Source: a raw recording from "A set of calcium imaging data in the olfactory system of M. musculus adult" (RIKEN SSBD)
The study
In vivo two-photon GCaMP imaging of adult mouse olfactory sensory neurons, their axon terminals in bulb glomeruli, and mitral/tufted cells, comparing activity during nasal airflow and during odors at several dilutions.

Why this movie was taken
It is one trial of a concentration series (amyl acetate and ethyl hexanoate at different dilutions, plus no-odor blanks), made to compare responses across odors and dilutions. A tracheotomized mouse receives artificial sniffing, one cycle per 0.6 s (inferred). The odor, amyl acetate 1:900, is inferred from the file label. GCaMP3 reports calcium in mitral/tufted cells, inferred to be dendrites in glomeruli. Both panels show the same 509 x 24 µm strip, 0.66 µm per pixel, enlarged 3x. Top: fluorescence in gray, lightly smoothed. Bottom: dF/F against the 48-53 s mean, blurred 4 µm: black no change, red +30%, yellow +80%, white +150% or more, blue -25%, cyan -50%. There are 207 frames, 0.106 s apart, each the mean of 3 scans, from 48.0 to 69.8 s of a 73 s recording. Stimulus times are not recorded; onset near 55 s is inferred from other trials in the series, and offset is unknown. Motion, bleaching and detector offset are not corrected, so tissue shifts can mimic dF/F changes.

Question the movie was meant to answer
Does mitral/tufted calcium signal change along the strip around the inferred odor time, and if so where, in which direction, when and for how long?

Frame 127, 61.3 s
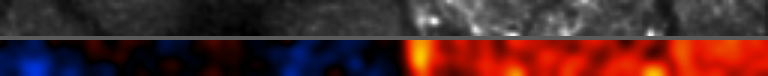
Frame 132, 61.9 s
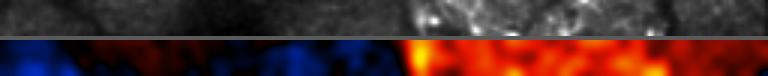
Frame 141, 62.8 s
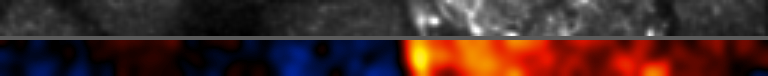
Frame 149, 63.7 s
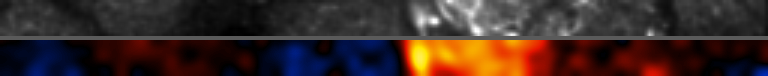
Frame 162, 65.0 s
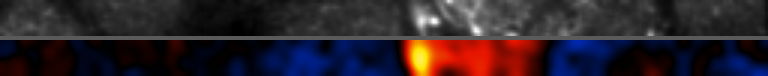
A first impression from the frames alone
Sniff-paced excitation outlasts the probable odor by over 8 s and first grows before waning. Frames: far-end excitation collapses near 61.3-61.9 s, but this glomerulus keeps cycling with the sniff. The notes' peaks rise from about 40-50% at 61.7 s to about 65% at 63.6 s, then decline to about 25%. Passively clearing odor or decaying calcium should not make successive peaks grow. Inference: release from inhibition, a lasting gain in airflow-driven receptor input, or residual odor acting on a very sensitive receptor just as adaptation recovers. The notes report the same after-response at 1:8100 but not with ethyl hexanoate, which favours an odor-specific receptor cause.

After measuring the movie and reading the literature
One glomerulus stays active after the odor ends
After a banana-like odor probably stopped, one small processing unit of a mouse's smell centre kept pulsing with each artificial sniff for about 7-8 more seconds in both trials with that odor (one per strength), while a neighbouring unit fell silent; the pulses first grew in only one of the two trials, and a bump of similar size also occurred without odor.

The tests that would decide the cause cannot be run: there is no odor trace, valve time, sensory-axon signal or same-dose repeat. What follows is one glomerulus in one mouse, one trial per condition.

Two of the tests that could be run went against the claim as written. Growth of the pulses appears in 1 of 2 amyl acetate trials; at 1:8100 the peaks are flat, then fall. And the blank shows a step of similar size at the same time in the same pixels (+0.15 against +0.18, profile correlation 0.93), larger than any other step in that trial. The profile match is not fully specific, since the 1:8100 change correlates at 0.70, and no such bump is visible under ethyl hexanoate, where the collapse could hide it.

The persistence holds. In 2 of 2 amyl acetate trials the bright glomerulus keeps pulsing with the sniff to about 68-69.6 s; in 2 of 2 ethyl hexanoate trials the same pixels, equally active, drop to or below baseline within about 1-2 s of the inferred offset. Indicator decay alone is excluded. Offset near 61-61.5 s is inferred from the far-right glomerulus and from the ethyl hexanoate trials. Movement is below one pixel and saturation is small. Three-scan averaging, blur and the chosen baseline could not create it; the excerpt's end at 69.8 s hides the final return.

A further feature is seen: in both amyl acetate trials the pulse moves about 60-75 ms later in the cycle between 61.7 and 63.0 s and stays there, while blank timing is constant. So the drive changed then; unchanged odor delivery to 64 s is unlikely.

My reading, about 50%, is continued amyl acetate-specific receptor drive (clearing odor or slow sensory-neuron deactivation) with a small offset-locked bump on top. In its favour, the 1:900 decay is the 1:8100 decay delayed by 1.6 s, better than a scaled copy. Later pulses could mean weaker drive, since M/T latency shortens with concentration (PMC5890244), although the two doses here do not differ in timing during odor. The main evidence against is that the far-right glomerulus, strong at both doses, ends promptly with a lag of only 0.15 s, so any residual odor must be very low. Disinhibition (about 22%) and persistent firing (about 14%) remain open.

The nearest paper I opened, PMC8059884, already describes glutamate input to M/T dendrites that outlasts odor in a glomerulus- and odorant-specific way. What may be new is the timing shift (2 of 2 trials) and, weakly, the regrowth (1 of 2). The source paper was not available, so it may plot these trials.

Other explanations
1. Release from inhibition or rebound as main cause, about 22%. For: G5 rises at offset in Aa 1:900 (0.40 to 0.46); the blank's bright glomerulus is slightly low at 58.6-61 s, then overshoots; G2 rises around offset in 2 of 2 Ehx trials. Against: G6 collapses identically at 1:8100 without growth; the after-response lasts 7-8 s.
2. Persistent M/T firing (intrinsic or mGluR-type), about 14%. For: a known kind (Matsumoto 2009, seen only as cited). Against: Ehx leaves none; pulses stay fully sniff-paced.
3. Lasting gain on airflow-driven input, about 9%. For: pulse timing moves toward the airflow phase. Against: it stays about 40-45 deg early of this glomerulus's pre-odor phase, and amplitude is about 3x baseline.
4. Odor still delivered unchanged to about 64 s, about 3%. Against: G6 and Ehx responses end near 61.5-62 s and Aa pulse timing changes between 61.7 and 63.0 s. Valve times are unrecorded, so this cannot be fully excluded.
5. Motion, bleaching, saturation or processing artefact, about 2%. The strip shows one plane, so a slow focus change is not directly measurable, but it would not be odor-specific and sniff-paced. Averaging 3 scans (0.106 s) against a 0.6 s sniff cannot create second-long persistence or growth; the 48-53 s baseline only scales the trace; blur could mix neighbours but growth is present at x 450-529 in every ten-pixel bin. The excerpt ends at 69.8 s, before Aa 1:900 is clearly back to baseline.

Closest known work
Nearest opened: PMC8059884 (passages). Glutamate input onto M/T dendrites shows 'prolonged increases that returned slowly to baseline after odorant offset', specific to glomerulus and odorant, and stronger adaptation at higher concentration. Same: odor- and glomerulus-specific outlasting excitation. Left as new: the 60-75 ms later pulse timing after offset (2 of 2 trials) and brief regrowth (1 of 2), not mentioned in the passages I read.
PMC13066794 (passages): odor-specific post-odor M/T glomerular activity for seconds, mostly inverted relative to ON; here the same glomerulus stays ON.
PMC11908152 (passages): non-monotonic dose responses in nearly half of M/T glomeruli; not after offset.
PMC5890244 (passages): M/T latency decreases with concentration; first sniff of odor only.
PMC6397952 (passages): M/T cells sensitive to concentration decrements, on the scale of a sniff.
PMC3578271 (passages): OFF responses of juxtaglomerular neurons, isoamyl acetate included.
PMC8578712 (passages): cites mGluR in prolonged M/T responses.
PMC3610170 (passages): odor offset can look like a response when sniffing changes; here sniffing is artificial.
Not opened: PMC3761593 (Patterson 2013, odor afterimage; not in the open collection) and Matsumoto 2009 (persistent mitral discharge).

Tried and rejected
- Tissue shift: <1 px within trials.
- Spill from the bright spot at x about 420: growth in all bins to x 529.
- Passive decay alone: Ehx control.
- First reader's claim that 1:8100 shows the same: holds for persistence, fails for growth.
- Free per-trial frequency fits gave drifting phases; replaced by one fixed clock and checked by direct peak times. The G2 and left reference regions themselves shift during odor, so they serve as clocks only before and after it.
- Growth of sniff amplitude: mostly mean level.
- A first script failed on an empty ROI.
- Simple scaling or offset between the two doses' decays: worse than a 1.6 s lag.
- Not runnable: odor trace, axon-terminal imaging, same-dose repeats.

